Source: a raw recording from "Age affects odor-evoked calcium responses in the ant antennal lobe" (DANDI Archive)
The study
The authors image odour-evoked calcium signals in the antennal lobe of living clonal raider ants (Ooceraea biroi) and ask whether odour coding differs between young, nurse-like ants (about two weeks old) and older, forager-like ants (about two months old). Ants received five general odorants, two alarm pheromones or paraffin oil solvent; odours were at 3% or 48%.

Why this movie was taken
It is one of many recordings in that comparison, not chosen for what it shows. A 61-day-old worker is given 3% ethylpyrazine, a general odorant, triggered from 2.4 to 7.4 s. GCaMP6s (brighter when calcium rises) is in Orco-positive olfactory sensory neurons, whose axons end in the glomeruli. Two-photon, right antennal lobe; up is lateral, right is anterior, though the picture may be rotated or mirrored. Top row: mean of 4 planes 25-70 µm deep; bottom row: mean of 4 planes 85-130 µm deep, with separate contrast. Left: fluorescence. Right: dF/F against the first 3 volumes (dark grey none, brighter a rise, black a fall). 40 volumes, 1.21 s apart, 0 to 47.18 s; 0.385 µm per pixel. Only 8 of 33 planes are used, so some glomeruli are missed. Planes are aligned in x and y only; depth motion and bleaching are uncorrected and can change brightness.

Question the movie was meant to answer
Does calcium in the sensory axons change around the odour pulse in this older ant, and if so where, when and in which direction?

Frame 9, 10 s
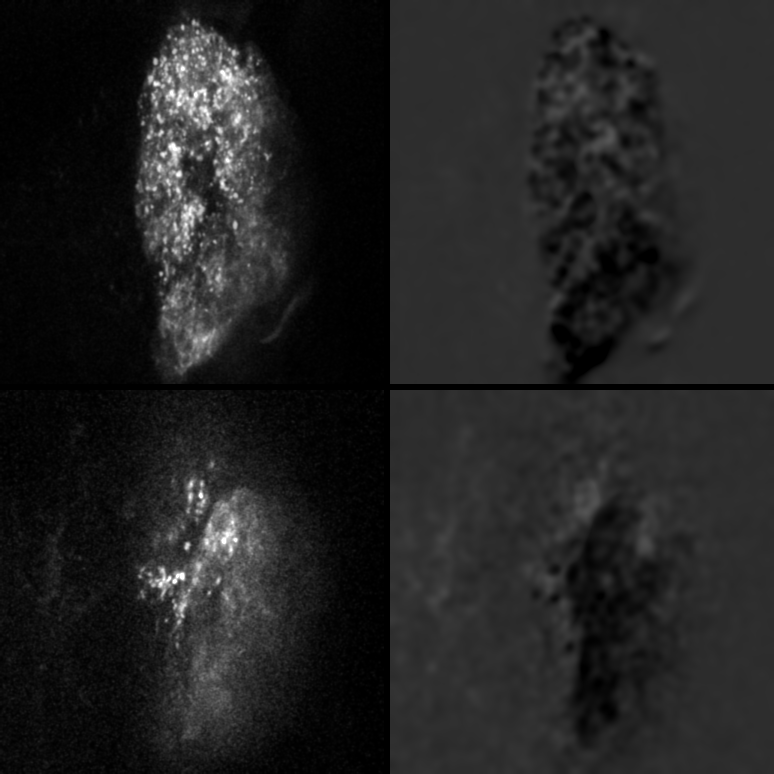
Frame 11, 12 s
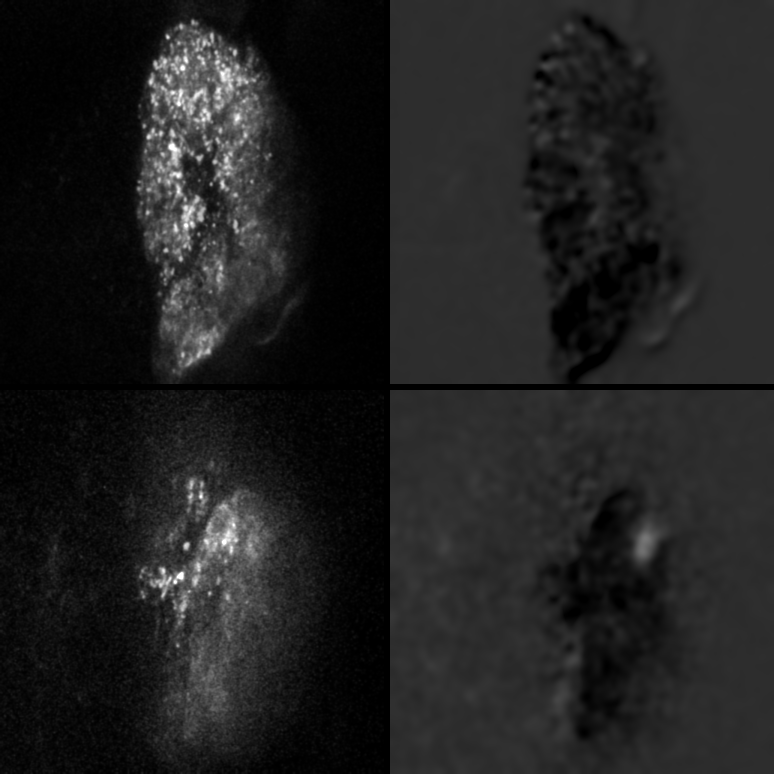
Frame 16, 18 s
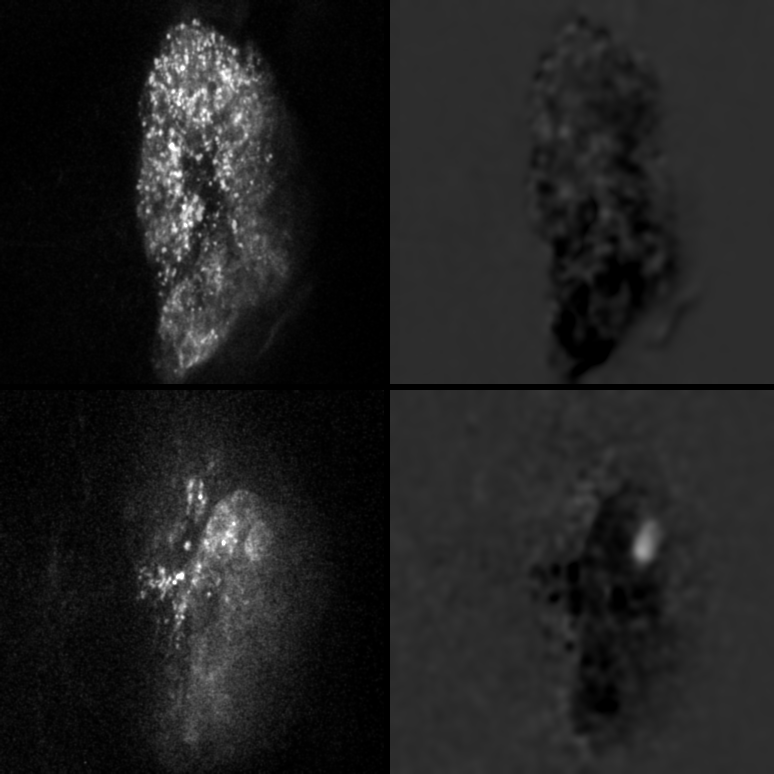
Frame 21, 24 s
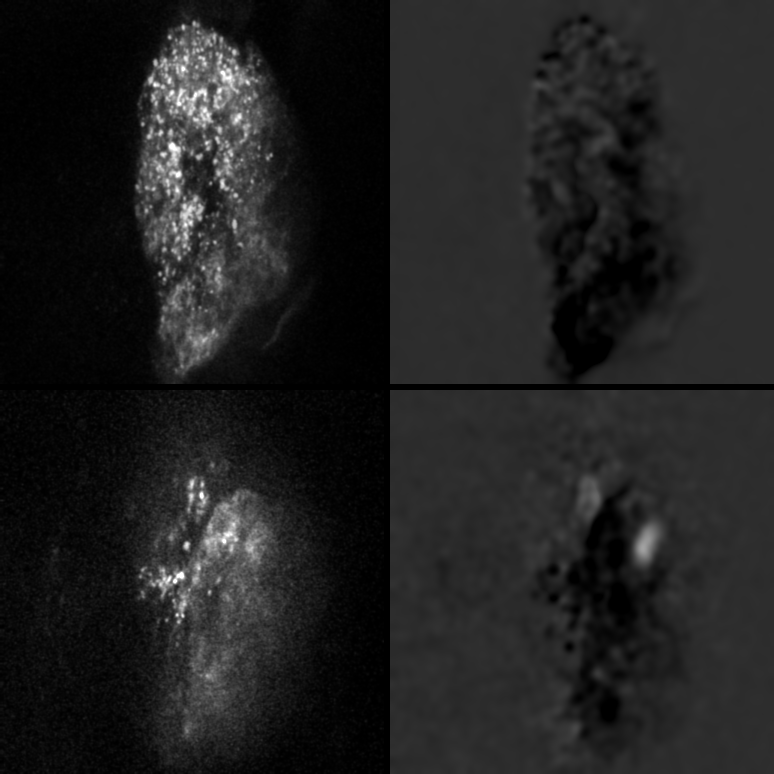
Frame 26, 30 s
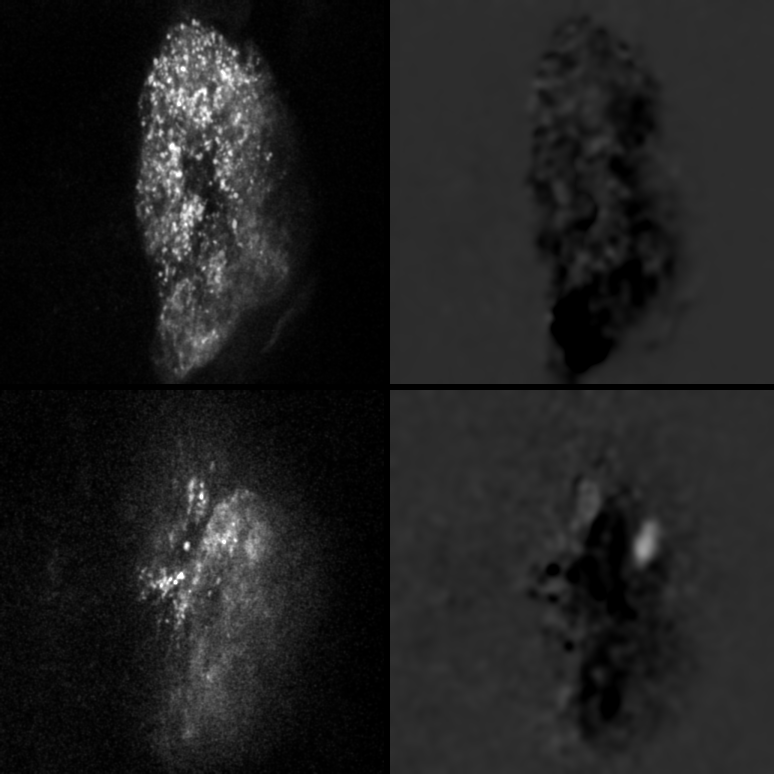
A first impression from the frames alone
One glomerulus-like axon group rises late and stays raised for over 30 s after a 5 s pulse. Seen: this group is weak at 8-10 s, clear at 12 s, on a plateau of about 40-50% from 18 s, and back to about half that by 47 s. It keeps its place while its surroundings fall. Known: GCaMP6s decays within a few seconds once firing stops, so indicator decay alone cannot hold the signal this long. Inference: lingering odour, persistent receptor firing or slow presynaptic calcium clearance. My notes record the same group rising in a repeat ethylpyrazine trial and not with isopropanol, which argues against drift as the main cause. The long presynaptic signal is the unusual part, because it would feed downstream neurons long after the nominal stimulus.

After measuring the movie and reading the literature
Ant smell signal long outlasts the odour pulse
In four of four ethylpyrazine recordings from three older clonal raider ants, a small patch of smell-nerve endings brightened several seconds after a five-second odour command and was still bright about 35 seconds later; whether odour lingered, receptors kept firing or the endings cleared calcium slowly is untested.

What cannot be decided here comes first: no odour measurement at the antenna, no spikes, no solvent movie and no full 3D stack, so the cause of this long signal is untested.

What is seen is solid. In the deep planes a patch of sensory axons about 13 x 7 µm brightens from 8-11 s, reaches about 60% above baseline near 23 s and is still 34% above it at the end, while the lobe dims by about 15%. None of 1,422 equal patches rose more than 6%. The reader's observation is confirmed.

A compact, late, long rise appears in 4 of 4 ethylpyrazine recordings, from three ants. It lies in the same place in both trials of this ant, at a similar edge in one other ant and at a medial place in the third, so one shared glomerulus is not claimed. It is absent in the one isopropanol trial of this ant: every patch within 10 pixels of the matched position falls.

Could processing have made it? Each panel averages four planes 15 µm apart, so the patch may blend more than one glomerulus, and depth is uncorrected. The slow rise does correlate with slow loss of texture outside the patch (-0.49, and -0.67 in the repeat). Repetition at the same place and its absence under similar drift with isopropanol make drift a poor main cause, but it may distort amplitude and tail. I measured the fluorescence panels, not the display-compressed change panels, and another baseline gives nearly the same values.

Of the reader's three causes, none is proved. A 5 s drive with decay up to 10 s fits badly in 3 of 4 movies; 30-40 s fits. In the repeat trial the usable 25 s hardly constrain length. An unannounced lobe-wide event in that trial decays in 5-6 s in other deep regions, so the indicator is not generally slow. I first took its decay inside the focal group as proof that these axons clear calcium quickly. A spatial check went against that: the event has no peak in the group and grows toward a neighbour. Slow clearance there stays possible, at about 15%.

I favour odour arriving slowly and lingering, because lateness and length would share one cause. 3-Hexanone was earlier and shorter, but dose, age and ant also differed. Persistent receptor firing remains a real rival: PMC4735300, the nearest paper opened, describes minutes-long firing in fly neurons and likens it to pyrazine ligands.

The source paper sums responses to frame 40 and reports one slow 3-hexanone decline, but not this ethylpyrazine time course in the passages read. What is left as new is a repeatable ant case of a known kind.

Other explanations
1. Receptor-level persistence (supersustained firing), about 25% (within the 70%): for, repeatable, odour-selective against one other odour, known in flies; against, does not explain the 6-8 s lag after the trigger; no spikes recorded. 2. Slow presynaptic calcium clearance in this group, about 15%: not excluded, since the second-event test is inconclusive for this group; against, other regions of the same lobe decay in 5-6 s, and clearance alone does not explain a rise continuing to about 23 s. Slow indicator as such is unlikely for the same reason. 3. Depth drift bringing a bright group into the planes, about 8% as the main cause: for, texture loss and its slow correlation with the trace; against, same place in a second trial, timing within about 2.5 s in 4 of 4 recordings, absent in 1 of 1 isopropanol trial with similar drift. It may change amplitude and tail. 4. Other, including central modulation or an air-switch response, about 7%: isopropanol argues against an air-switch response; solvent not tested.

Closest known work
Nearest opened: PMC4735300 (passages): in Drosophila some odorants give Or42b neurons firing for minutes after a 0.5 s puff, and it likens this to 'pyrizine [sic] ligands' of Or33a and Or59b, citing Montague 2011 (PMC3116233, not in the open collection). Same: odour-specific responses outlasting a brief pulse. Differs: fly spikes, with arguments against residual odour. Left as new: the case in ant sensory axons with ethylpyrazine, cause unknown. PMC5960692 (opened): Drosophila ORN axon calcium has odour-specific on, off and prolonged classes with PID-checked pulses; most positive responses end within 20 s. PMC2841603 (opened): Camponotus projection neurons return over seconds, some with a prolonged tonic part; different cell type. PMC3499765 (opened): receptor type sets OSN dynamics. PMC11265976 (opened): slow 3-hexanone decline in PGb of old ants. PMC13733831 (abstract only): synchronous spontaneous OSN events in pupae, possible relative of the second event.

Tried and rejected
Drift as main cause: shift, texture, repeat and isopropanol comparison. Chance patch. Neighbour glow as source of the odour rise: surround subtraction leaves it. My own earlier claim that this group clears a second calcium load in 5 s: withdrawn, the event is not centred on the group. My first 5 s box fits had onset capped at 11.5 s; redone to 13 s and with free duration; main-movie 5 and 10 s fits still sit at that bound. One shared glomerulus in 3 ants: rejected for rec_16038190. Searches: checks.

